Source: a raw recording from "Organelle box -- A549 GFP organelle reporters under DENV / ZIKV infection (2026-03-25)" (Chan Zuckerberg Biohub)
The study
Live A549 human lung adenocarcinoma cells, each well carrying one GFP-tagged organelle marker, were imaged in 3D every 6 h on a spinning-disk confocal under four conditions: two uninfected replicate wells, Dengue virus and Zika virus. Here the marker is G3BP1, used for stress granules.

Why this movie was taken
It is one field of uninfected control well B5, part of a systematic collection (17 uninfected, 9 Dengue and 9 Zika fields with this marker), not chosen for any event. Left panel: reserved for the GFP maximum projection, but GFP was not recorded in any of the four frames, so its blackness says nothing about G3BP1. Right panel: one plane of label-free phase reconstructed from brightfield. Frames are at 0, 6, 12 and 18 h after the first frame; 0.353 µm per pixel. No virus was added to this well. Cells can move, divide or detach unseen between frames; drift and focus were not corrected, and fields of one well may overlap. The machine-predicted nucleus and membrane channels are not shown.

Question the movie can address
In phase alone, what do the number, shape, spread and arrangement of uninfected cells look like at each time point, as a reference for the infected wells?

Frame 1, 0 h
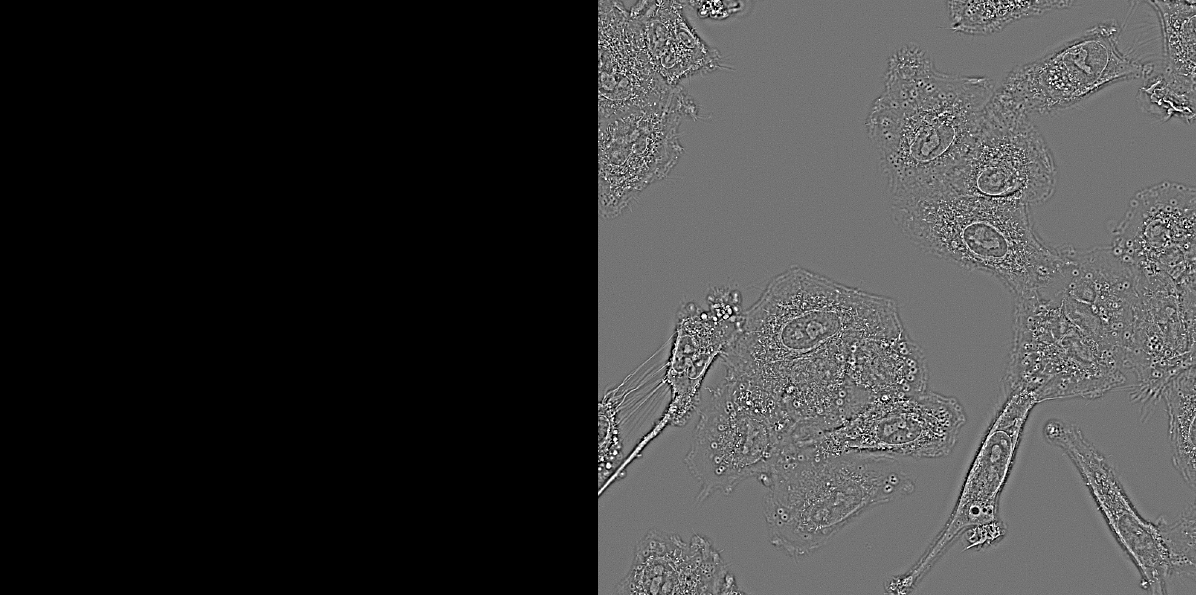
These are A549 cells, a human lung adenocarcinoma line derived from alveolar epithelium, which crawl and divide on the substrate and join into loose epithelial islands. They carry GFP-tagged G3BP1, an RNA-binding protein known from other work to be diffuse in unstressed cytoplasm and to condense with stalled mRNAs into stress granules when translation initiation is blocked. Flaviviruses, the family of Dengue and Zika, limit that response in other cells (PMC6613768). This well received no virus, and GFP was not recorded, so phase, which follows refractive index, can report cell form and organisation but not stress-granule state.

At the start the culture is subconfluent: roughly two dozen cells, some cut off by the field edge, form islands over about half of the substrate. Most are well spread, with thin lamellae surrounding a granular perinuclear zone, probably rich in mitochondria and vesicles. Many have smooth oval nuclei with distinct nucleoli, but one cell at the upper left appears to hold several rounded nuclear profiles and another, right of centre, a creased nucleus. Others are spindle-shaped, and one at the left is linked to its neighbour by taut fibres, probably retraction fibres left as the cells pulled apart. Round, ring-like bodies cluster in several cells and could be lipid droplets, endolysosomes or lamellar-body-like vesicles. No clearly mitotic cell is evident. Uninfected cells are therefore already diverse in shape, vesicle content and nuclear form, so none of these alone would indicate infection.

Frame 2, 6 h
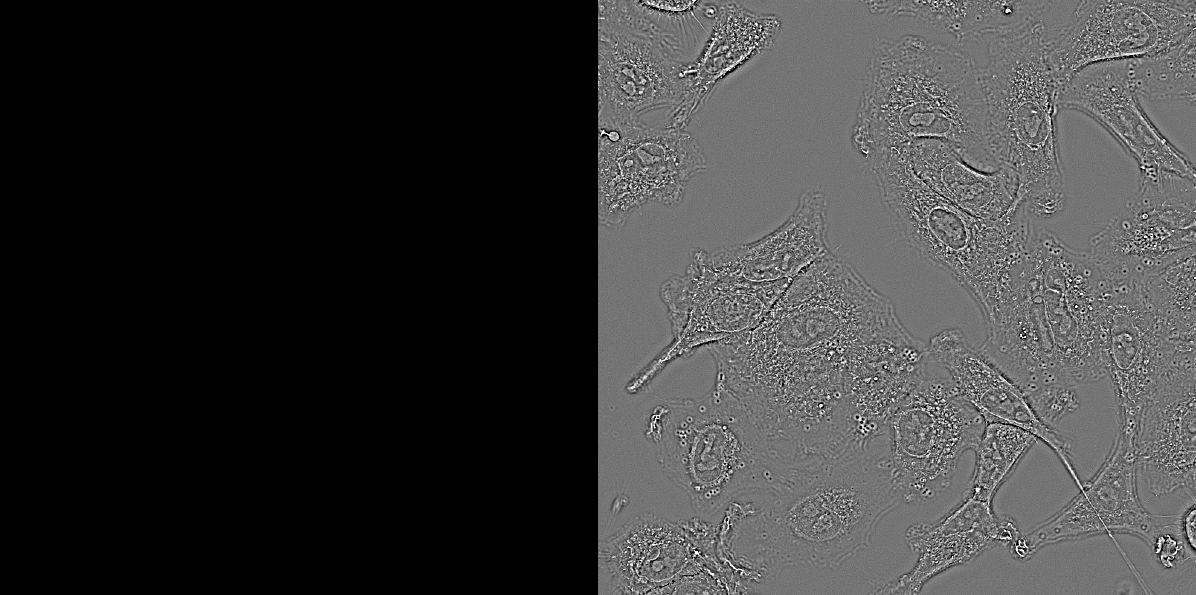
The uninfected cells spread and crawl, raising coverage of the substrate from about half to between two-thirds and three-quarters and rearranging their islands. The broad central-left cell has barely moved, but two narrower cells now lie along its upper-left flank, one trailing a long process like that of the narrow cell seen there before. The taut fibres at the left are gone, having probably detached or retracted.

A spindle cell that pointed into the gap between the central islands has probably crawled into it: a similar cell there now has a broad front against its neighbours and a long, thin tail behind, lying across another cell. If it is the same cell, its front advanced roughly 50 µm in 6 h, about 8 µm per hour. In migrating cells generally, actin polymerisation drives the front forward and myosin contraction pulls in a slowly releasing rear. With other elongated cells, it appears to close one end of the gap.

Two cells cut off by the field edges have rounded outlines, the upper-left one with radial fibres. This could be mitotic rounding or detachment, since both can leave retraction fibres in other cells (PMC10165398); no chromosomes are resolved.

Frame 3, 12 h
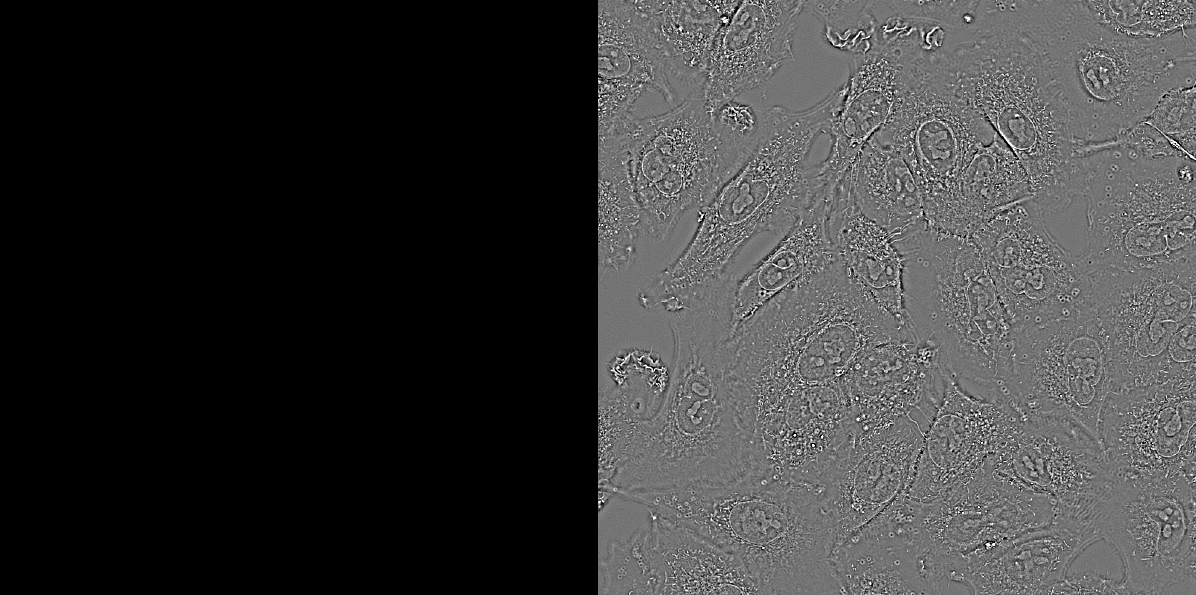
The uninfected cells have closed most of the open substrate, turning separate islands into a nearly continuous sheet over about nine-tenths of the field. Spread cells now fill much of the upper-left clearing and the lower-centre gaps, while thin lamellae narrow the channel between the central islands. A compact cell has appeared in that channel, with fine fibres running from its flank, probably retraction fibres left as its edge withdrew. Folded ridges at the upper and left lamellar margins are probably actin-driven membrane ruffles.

More nuclei are visible, so crowding probably reflects division, immigration or both; six-hour gaps hide which. Spread cells occupy the sites of both rounded edge cells, which would fit mitotic exit, though identity is uncertain. The long-tailed cell in the gap cannot be followed, but its tail is gone.

Several cells show lobed or closely paired nuclei, possibly binucleate or overlapping cells. They are most frequent on the right, but a cell in the left-hand group also has a nucleus of about three rounded lobes, so the trait is not confined to one neighbourhood. Nucleoli look sharper, which a focus shift could explain. Such nuclei therefore occur without virus.

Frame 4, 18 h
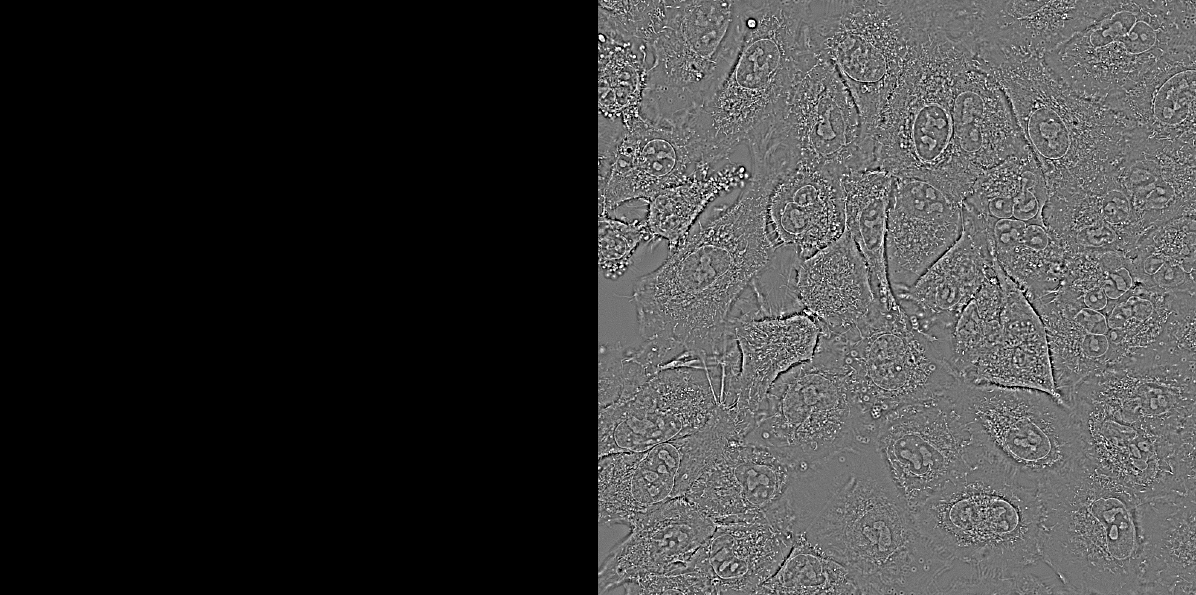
The uninfected cells keep rearranging within a nearly continuous sheet. They have filled most of the central channel with narrow, wedge-shaped and polygonal cells, whose sharp, straight margins suggest thicker edges, perhaps under actomyosin tension or lying over neighbours. Several show dense granules but no clear nucleus, perhaps because this plane misses it. The compact channel cell may have become the slender central one, but neighbour changes make that uncertain.

Packing is uneven. At the left, narrow cells have beaded margins, which could be blebs or vesicles in retracting cells; early death cannot be excluded. Below them, straight fibres cross a thin area, probably retraction fibres. The earlier ruffles are gone, consistent with their transience.

Several cells contain clusters of rounded nuclear profiles with nucleoli, strengthening the case for multilobed or multinucleate cells. Most lie on the right, but a cell beside the former channel also has two joined lobes. Failed cytokinesis or faulty chromosome segregation could produce them, but neither is seen. No clear mitosis is visible. Crowding, angular shapes and abnormal nuclei are thus part of the uninfected baseline.

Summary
A549 cells spread by pushing out thin, probably actin-driven lamellae, pull on neighbours and substrate, and add cells by division. These processes can turn islands into a sheet. At 0 h roughly two dozen cells, including edge-cut ones, formed loose islands over about half of the substrate. By 6 h they covered two-thirds to three-quarters: taut fibres at the left were gone, and elongated cells, one trailing a long tail, had apparently closed one end of the central gap. Two rounded edge cells could have been in mitosis or detaching. By 12 h spread cells covered about nine-tenths and ruffles stood at some margins. By 18 h roughly forty-five cells formed a nearly continuous sheet, with sharp-edged, wedge-shaped cells in the former channel and several clustered-nucleus cells, mostly on the right. The rise in number would fit the 21 h mean time between A549 divisions measured elsewhere (PMC4964947), but immigration also contributes to an unknown degree. GFP was not recorded, so G3BP1 and stress granules remain unknown in these cells.

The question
This movie answers it partly. Uninfected cells were sparse, mostly broad or spindle-shaped islands at 0 h. They were still gapped but bridging at 6 h, nearly confluent with many clear nuclei at 12 h, and unevenly packed with polygonal, narrow and multilobed or multinucleate cells at 18 h. Hand counts of about 26, 33, 39 and 45 suggest a steady rise in cell number. Coverage grew in every interval and most between 6 and 12 h. Counts are approximate, by several cells, because margins overlap and edge cells are cut off. Focus may affect nuclear visibility, and six-hour gaps prevent reliable tracking. One field cannot give the spread between wells; another field of this well was clearly less covered at 18 h. Infected fields should be compared at matched times and densities, since vesicles, narrow cells and odd nuclei occur without virus.

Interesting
1. Cells with several rounded nuclear profiles are most frequent on the right at 12 and 18 h, but occur elsewhere too and probably from 0 h. In uninfected fields of this well and the replicate well where GFP was recorded, many cells likewise show two or more nuclear lobes as dark shadows within one G3BP1-filled cytoplasm, already at 0 h. I am therefore confident that this is a common trait of these cells, although overlap may explain some here. Failed division, missegregation or fusion could produce it. Minute-scale imaging of labelled histone and membrane would tell.

2. Crumpled crests mark free margins or protrusions from 0 to 12 h but are scarce at 18 h. Contact may suppress ruffling; in a replicate-well field a few crests persist at 18 h beside the remaining gaps. The ruffles might take up fluid by macropinocytosis. Confidence is low to moderate. Fast actin imaging with fluorescent dextran, at controlled densities, would test both.

3. Sharp-edged cells, several without a clear nucleus in this plane, occupy the closed channel at 18 h. They may be taller, under tension, or lying over neighbours. Confidence is low. The z-stack would show their height, and myosin staining with laser cutting of an edge would test tension.

